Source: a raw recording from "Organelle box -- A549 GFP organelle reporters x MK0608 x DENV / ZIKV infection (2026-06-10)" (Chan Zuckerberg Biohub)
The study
Live A549 human lung adenocarcinoma cells carrying one GFP organelle marker and one mCherry virus reporter are filmed with or without dengue or Zika virus, and with MK-0608 (an inhibitor of viral genome replication) or its solvent DMSO. For this marker the archive has uninfected and Zika-infected wells, each with DMSO or 30 µM MK-0608.

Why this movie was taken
It is one of 16 fields of well C6, Zika virus with DMSO; fields may overlap and are not independent replicates. It was not chosen for what it shows. Top left: GFP-G3BP1, a stress granule marker (maximum projection, perhaps not the cells' whole depth). Top right: label-free phase, one plane. Bottom left: mCherry pAL17, a Zika translocation sensor; from general knowledge, such sensors are anchored in the endoplasmic reticulum and move to the nucleus once cut by viral protease. Bottom right: merge, GFP green, mCherry magenta. Spinning-disk confocal, 0.352 µm per pixel, fixed contrast, gamma 0.7; bright parts can saturate. Four frames, at 0, 6, 12 and 18 h after the first; filming began a few hours after virus was added (exact time and dose not given). Cells can move, divide or detach unseen between frames. No bleaching, drift or focus correction.

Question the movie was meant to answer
Do the distributions of G3BP1 and the Zika sensor, and the cells' appearance, change over 18 h, and do cells differ from one another?

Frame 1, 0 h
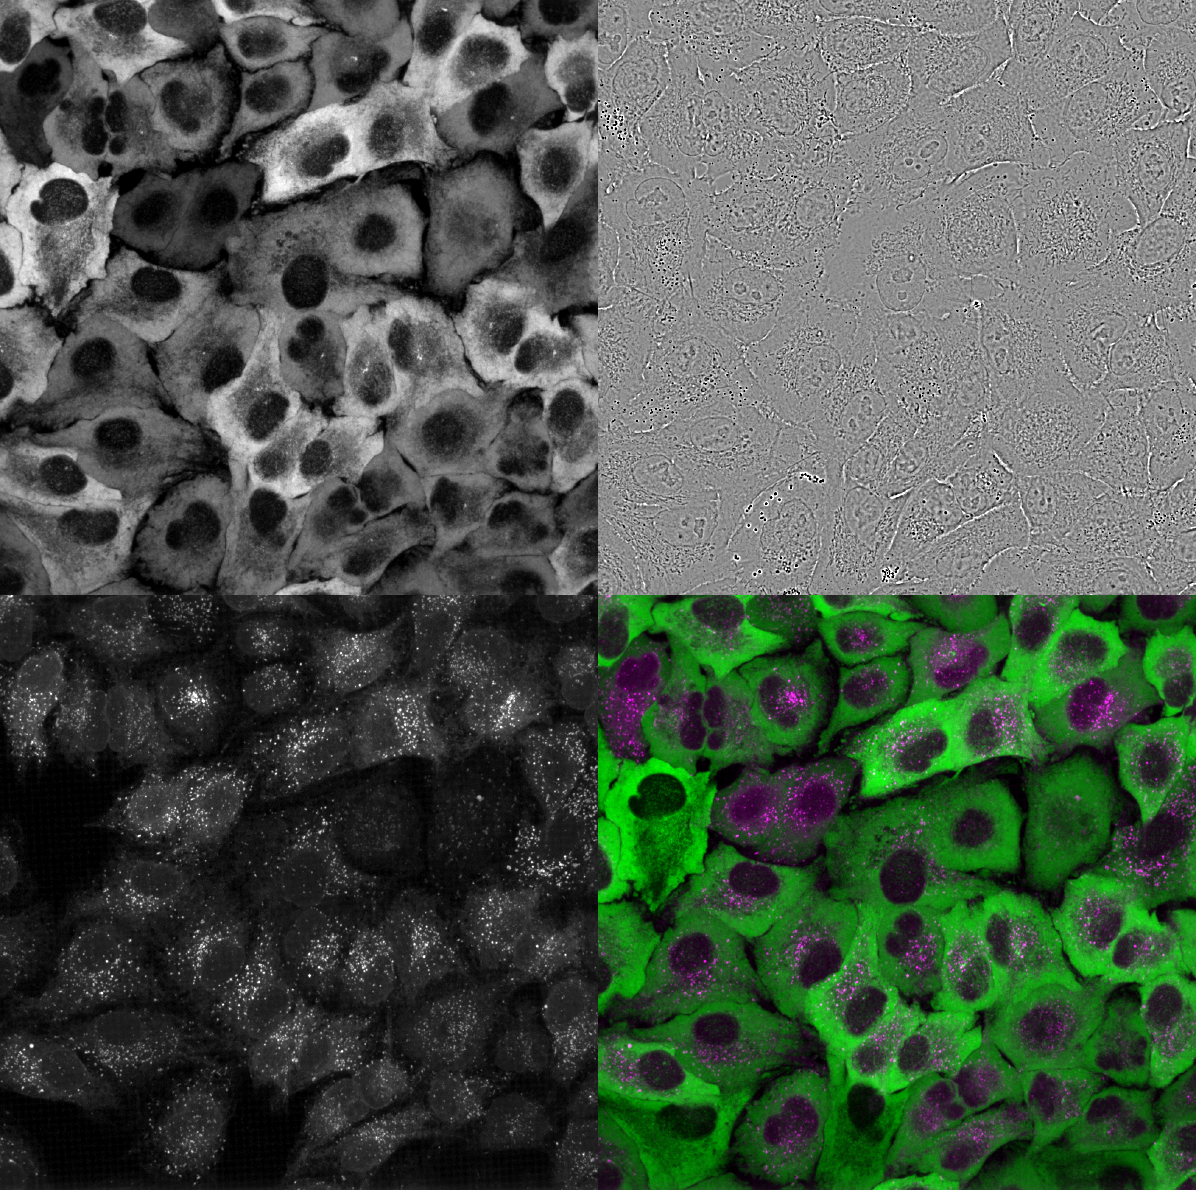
These A549 lung epithelial cells form a nearly confluent sheet, and so far they show no clear response to Zika virus. G3BP1 is an RNA-binding protein that, in unstressed cells, is dispersed in the cytoplasm. When translation initiation stalls, it condenses with untranslated mRNA into stress granules. Here it is spread through the cytoplasm and largely excluded from nuclei, with only a few small bright specks in some cells, so there is no widespread granule assembly. Its level differs severalfold between neighbours, probably reflecting uneven transgene expression rather than infection.

Zika translates its genome at the ER, where its NS2B-NS3 protease cuts the viral polyprotein. That protease should also release the sensor to the nucleus, and with DMSO alone nothing blocks genome replication. The sensor now lies mostly in cytoplasmic puncta, often clustered near nuclei, over a weak diffuse signal. The puncta may be lysosomes holding degradation-resistant mCherry, or aggregates. Some nuclei carry faint signal, but none stands out strongly, so cleavage is absent or still below what this sensor reveals. A few cells have almost no sensor and could not report infection. Phase shows flat, spread cells with visible nucleoli; several have lobed or multiple nuclei, already present at this early time and so not readily attributed to the virus.

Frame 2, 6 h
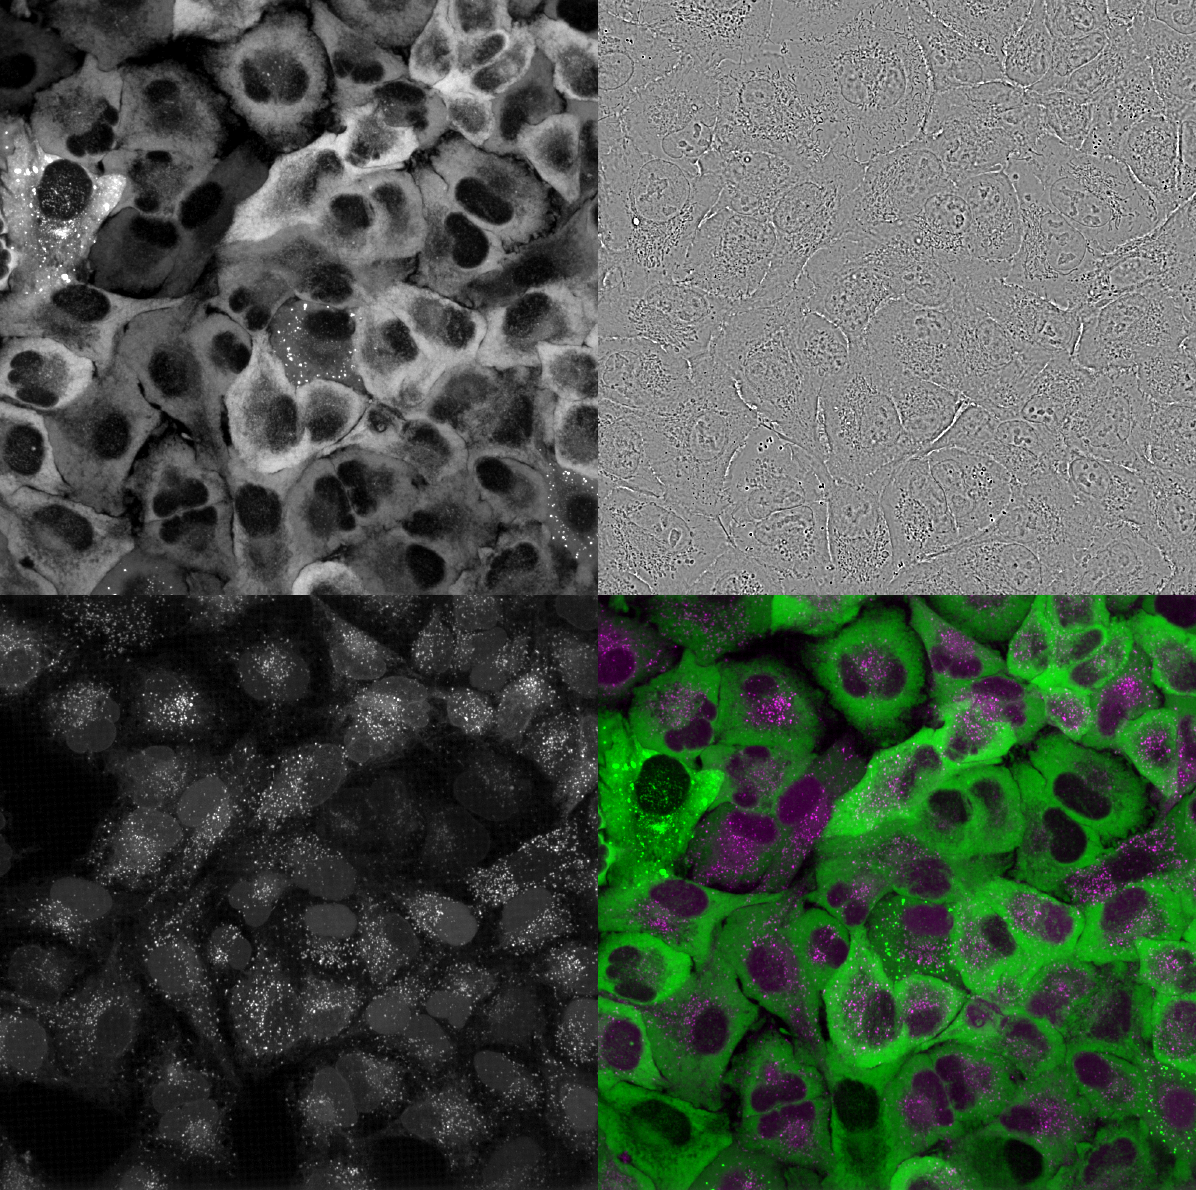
A minority of cells have now condensed G3BP1 into granules while most of the sheet keeps it diffuse, so the response is cell by cell. Bright cytoplasmic foci fill a strongly expressing cell at the left margin, smooth at 0 h, with some already clustered beside its nucleus. A dimmer cell near the centre, one at the lower right margin and, sparsely, one at the lower edge also respond. Since strong and weak expressers both do, overexpression alone is an unlikely cause. In other work Zika stalls initiation through PKR and the unfolded protein response (cited in PMC6613768). Double-stranded RNA can also drive G3BP1 into RNase L-dependent bodies in A549 cells (PMC10830107), so these foci may not all be classical stress granules.

The sensor now fills about a quarter of nuclei smoothly above nearby cytoplasm, including that of the central responder and of granule-free cells. Almost no nuclei do so in an uninfected field at this time, which favours early protease cleavage over free mCherry. The left cell lacks sensor and cannot report infection. Zika often suppresses stress granules, so their absence does not exclude infection. Where two large sensor-poor cells lay at 0 h there are now two pairs of nuclei, so both probably divided.

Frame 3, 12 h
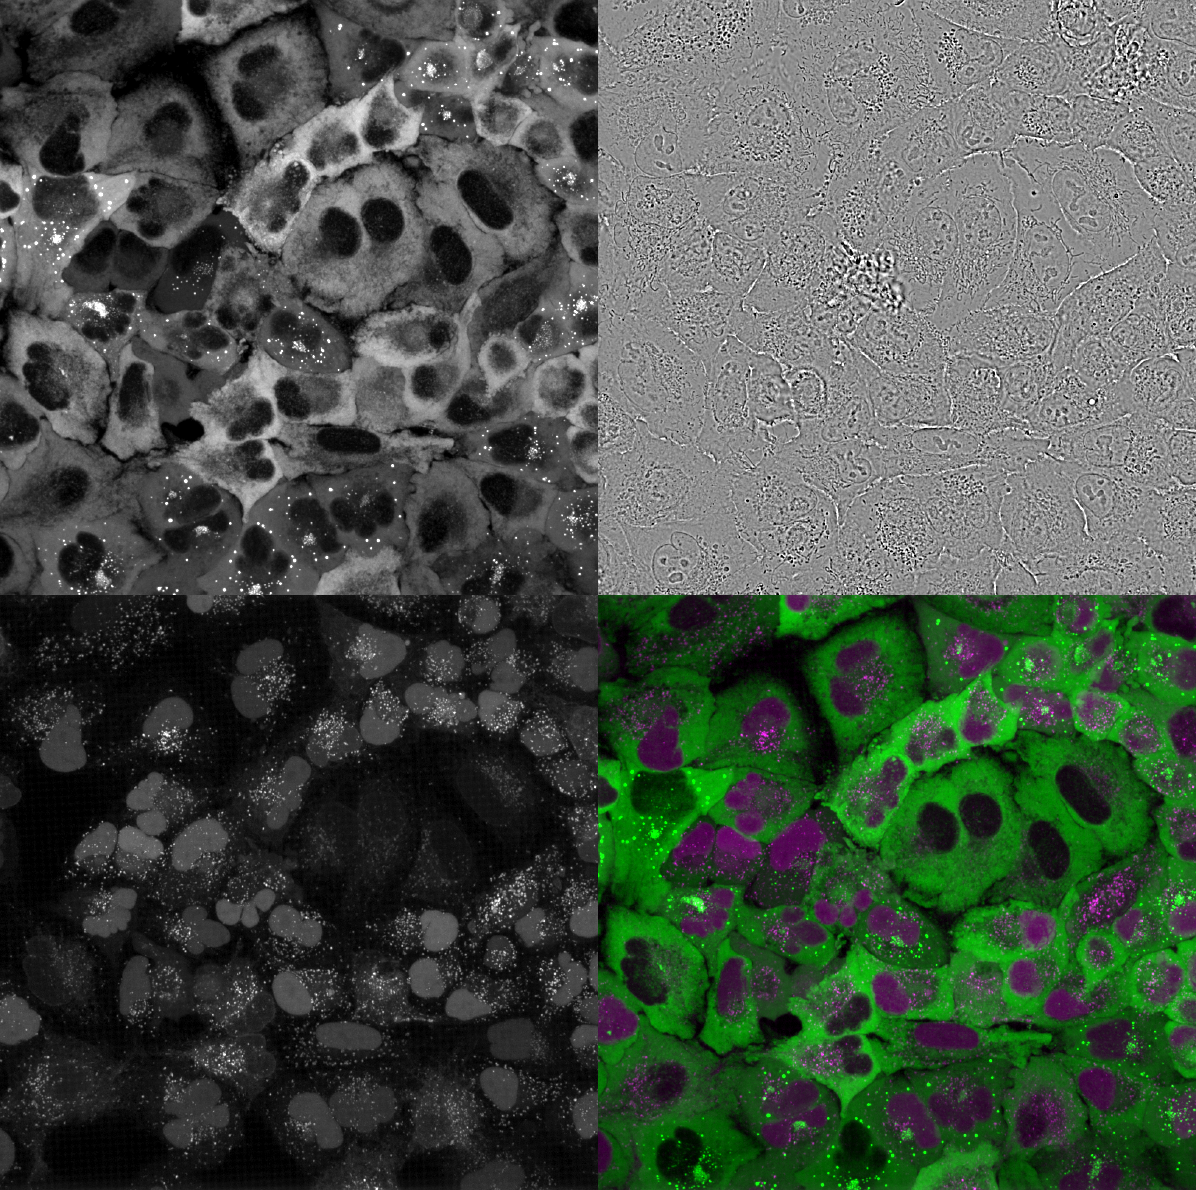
Zika infection has probably spread its effects through much of the sheet: G3BP1 granules now occur in many more cells, especially along the lower edge, upper right and right margin. In several, including the central responder, scattered granules are joined by a dense cluster beside the nucleus, of the kind the left-margin cell already had at 6 h. In other work Zika replication membranes gather there in A549 cells (PMC13288479). Whether G3BP1 joins them is disputed: it overlaps double-stranded RNA in Huh7 cells (PMC6613768) but is not enriched at replication organelles in RNase L-deficient A549 cells (PMC10830107). The clusters may therefore be ordinary granules, and no viral RNA marker tests this.

The sensor now fills about half of the nuclei well above nearby cytoplasm, favouring continuing protease cleavage over a passive background of free mCherry. Many of these nuclei are lobed or indented; the central responder's was oval at 6 h. The two readouts still diverge: a pair of weak G3BP1 expressers left of centre has bright sensor nuclei without granules, as suppression or timing could explain. Large cells with paired nuclei keep G3BP1 smooth but carry too little sensor to judge. Phase shows two coarse, blebbed patches, perhaps dying cells or their remains, but attached cells with sensor-filled nuclei lie at the same places.

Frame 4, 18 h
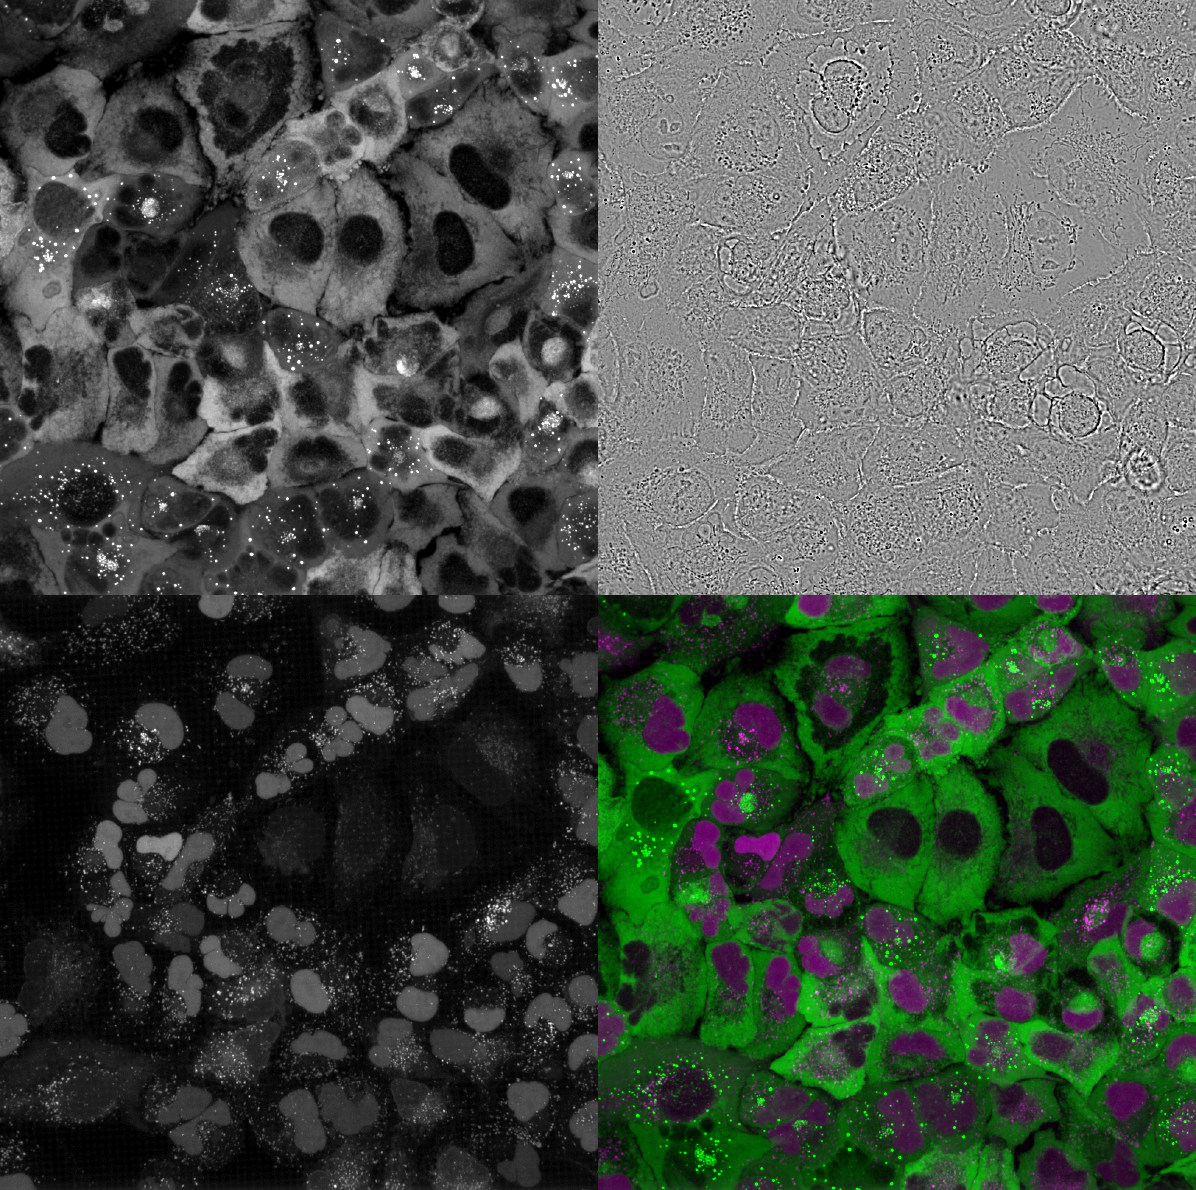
Infection has probably moved into a cytopathic phase in some cells. Near the upper edge, a cell whose G3BP1 was continuous at 12 h now has a scalloped, G3BP1-free zone around its nuclei, matched in phase by large rounded outlines. Similar outlines appear at lower right and around a cell left of centre. In other work, Zika swells ER-derived vacuoles in a paraptosis-like death (PMC6971992), which would fit, but no membrane marker identifies these.

Some juxtanuclear G3BP1 masses are now compact. Two of the clearest, at lower right, are ringed by these vacuole-like spaces and sit in the hollow of crescent-shaped nuclei. Cytoplasm packed by vacuoles could therefore produce them as readily as recruitment to replication sites. The central responder keeps scattered granules but has a looser cluster, so these assemblies remodel.

The sensor still fills about half of the nuclei, so the response is deepening more than spreading. One nucleus left of centre, in the newly vacuolated cell, is about 1.6-fold brighter but only about a tenth smaller in outline, so loss of area alone does not explain the rise. A large cell at lower left, smooth at 12 h, has filled with granules while its sensor stays cytoplasmic, so granules can appear without visible sensor release. A seam now separates the large central pair of nuclei, which probably belong to sister cells; both keep smooth G3BP1.

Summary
Zika translates and replicates its genome at the ER. Its protease should free the mCherry sensor to enter nuclei, while infection stress can stall translation and condense G3BP1 with mRNA into granules. At 0 h, G3BP1 was diffuse apart from a few specks, and the sensor was mainly in cytoplasmic puncta. By 6 h, a few cells had granules and about a quarter of nuclei held sensor well above nearby cytoplasm. By 12 h, about half of the nuclei did, granules were widespread and some clustered beside nuclei. By 18 h, neither had spread much further, but the contrast of sensor-filled nuclei had grown and some cells had large vacuole-like clearings, with compact G3BP1 masses in a few. This order suggests protease activity and stress rising together, with cytopathic change later in some cells. Most of the sheet remained attached. Large sensor-poor cells probably divided between 0 and 6 h and never formed visible granules. The coarse phase patches at 12 h need not have been dying cells, since attached cells lay at the same places.

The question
Largely answered for this field. Both distributions change: G3BP1 goes from diffuse (0 h) to granules in a few cells (6 h), then in many (12 and 18 h), while the sensor shifts toward nuclei from 6 h. Vacuole-like outlines appear chiefly at 18 h. Cells clearly differ: some have both signals, some nuclear sensor without granules, and some granules with little sensor. Sensor-poor cells cannot be scored for infection. A second Zika field of this well follows the same course. One uninfected field with each treatment shows neither granules nor a comparable sensor shift over 18 h. With MK-0608, one Zika field stays granule-free with little nuclear sensor, but another has a few granule-bearing cells at 18 h. The main changes are therefore tied to infection and need, or are strongly speeded by, viral genome replication, with the caution that each condition is one well. Lobed nuclei also occur in uninfected and MK-0608 wells, so they do not mark infection by themselves. Six-hour gaps leave the order of events within most cells unresolved.

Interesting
1. Some G3BP1 masses at 18 h are rounded, ringed by vacuole-like spaces and set against indented, sensor-bearing nuclei. They may be G3BP1 at replication compartments, or cytoplasm packed by vacuoles. Published work disagrees: G3BP1 overlaps double-stranded RNA in Huh7 cells (PMC6613768) but is not enriched at replication organelles in RNase L-deficient A549 cells (PMC10830107). Confidence is moderate for the association and low for the cause. Staining dsRNA, NS3, ER and another granule protein, plus brief cycloheximide, which dissolves ordinary stress granules, would test this.

2. The upper vacuolated cell had nuclear sensor at 12 h but no evident granules at 12 or 18 h. Cytopathic change may therefore not require persistent granules; brief ones could have been missed. Confidence is moderate. Faster imaging with an ER membrane marker, and PKR, RNase L or G3BP1/2 knockout, would test this and show which granules are RNase L-dependent bodies.

3. Sensor puncta grow sparser as nuclei brighten in both Zika fields, while they do not decline in the uninfected fields, so bleaching alone is unlikely. Cleavage may drain the pool that feeds the puncta, or infected cells may make less sensor. Confidence is moderate for the loss and low for the cause. Measuring total and nuclear mCherry per cell, with a cleavage-resistant sensor and lysosome marker, would separate these.

